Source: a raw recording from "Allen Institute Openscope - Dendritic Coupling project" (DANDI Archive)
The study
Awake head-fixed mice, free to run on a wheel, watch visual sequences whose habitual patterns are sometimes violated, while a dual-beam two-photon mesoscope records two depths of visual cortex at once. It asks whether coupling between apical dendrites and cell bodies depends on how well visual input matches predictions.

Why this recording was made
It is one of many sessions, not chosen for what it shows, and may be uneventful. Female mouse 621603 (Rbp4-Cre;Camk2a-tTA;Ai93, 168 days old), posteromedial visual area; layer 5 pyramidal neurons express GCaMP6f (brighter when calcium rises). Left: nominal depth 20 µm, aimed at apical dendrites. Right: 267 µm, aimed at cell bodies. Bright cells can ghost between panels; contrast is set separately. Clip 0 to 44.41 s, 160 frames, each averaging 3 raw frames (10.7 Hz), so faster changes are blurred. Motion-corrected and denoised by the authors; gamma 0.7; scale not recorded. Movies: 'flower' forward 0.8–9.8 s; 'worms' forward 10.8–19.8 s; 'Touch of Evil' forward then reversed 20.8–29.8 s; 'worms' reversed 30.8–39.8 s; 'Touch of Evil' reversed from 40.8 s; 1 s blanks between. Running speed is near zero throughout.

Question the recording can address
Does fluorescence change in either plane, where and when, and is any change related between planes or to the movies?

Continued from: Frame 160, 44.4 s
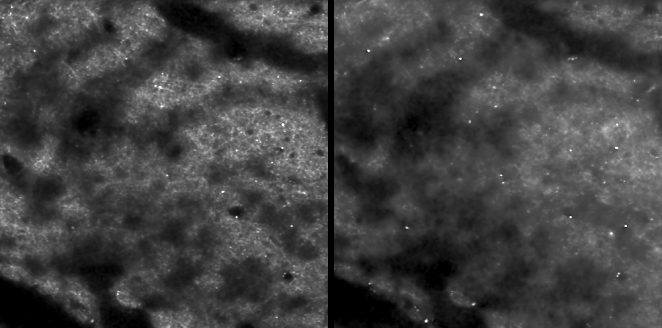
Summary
Layer 5 pyramidal neurons combine input to their cell bodies and basal dendrites with feedback reaching their apical tufts, and spikes can carry calcium signals between the two. GCaMP6f showed sparse activity in both planes, changing within fractions of a second against steady neuropil. Early on, isolated points and short branches brightened (0.8–8.4 s), including a cluster that stayed bright for many seconds. Grouped tuft events followed at 9.2–10.9, 13.7–14.0, 15.4–15.9, 23.2, 24.6–25.1, 30.2, 36.0–36.6, 38.5–38.8 and 42.2–42.5 s; those at 15.6 and 24.9 s covered the most area. Branches usually faded one by one, so several neurons contributed. The deep plane had its own transients, brightest in a fork-like process at 19.0–20.4 s. One compact deep structure fired at 15.9, 21.2, 30.2, 33.2, 38.8 and 44.4 s, each time with the same six short tuft segments.

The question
The movie answers partly. Fluorescence clearly changes in both planes. Much of the deep panel's steady texture and its exact copies of tuft shapes are leakage from the shallow plane. Real coupling between planes is nevertheless well supported for one deep structure: its signal and the mean of six tuft segments, none directly above it, correlate at r = 0.95, against at most 0.36 when one trace is shifted in time. Segments chosen from the first 25 s alone predict the rest equally well (r = 0.96). They stay quiet during other large tuft events, and neither plane leads within 0.28 s. Two more deep structures repeat with tuft segments, one at 14.0, 31.0 and 32.1 s, the other at 16.2 and 23.2 s. One neuron spanning both planes is the simplest reading, and in primary visual cortex trunk, soma and tuft are indeed tightly coupled [PMC6974354], but no dendrite is traced between planes and the deep signals may be trunks. Other deep structures fire with no visible tuft. The link to the movies is not shown: events fall within movies and blanks, with no consistent onset response. With single presentations and an unstated reversal time, violation responses, or any effect of prediction on coupling, cannot be judged.

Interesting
First, the best pair did not scale exactly. The tuft-to-deep ratio varied about twofold, lowest at 21.2 and 44.4 s and highest at 30.2 s, when more of the surrounding tuft was active. Tuft excitability or inhibition may set how far a burst spreads; the pairing is firm, this cause a guess. Many events per pair, with local tuft inhibition blocked, would test it.

Second, one deep structure fired at 7.3, 16.5, 22.1 and 35.2 s without any tuft segment following it. In primary visual cortex, about 40% of somatic events fade before the tuft [PMC6974354], so it may be failed spread, or its tuft may lie outside the plane. Tracing it through a volume would decide.

Third, calcium shifted from the upper to the lower stretch of one long tuft path between 24.6 and 25.1 s. The upper stretch had fired alone at 17.0 s, which favours two dendrites that meet over one branch with local events. Sparse labelling with tracing would separate these. The deep fork's decay deserves caution: its peak was clipped by the display, and a dark imprint of its shape preceded the flare at 17.3–18.4 s, probably from the denoising.

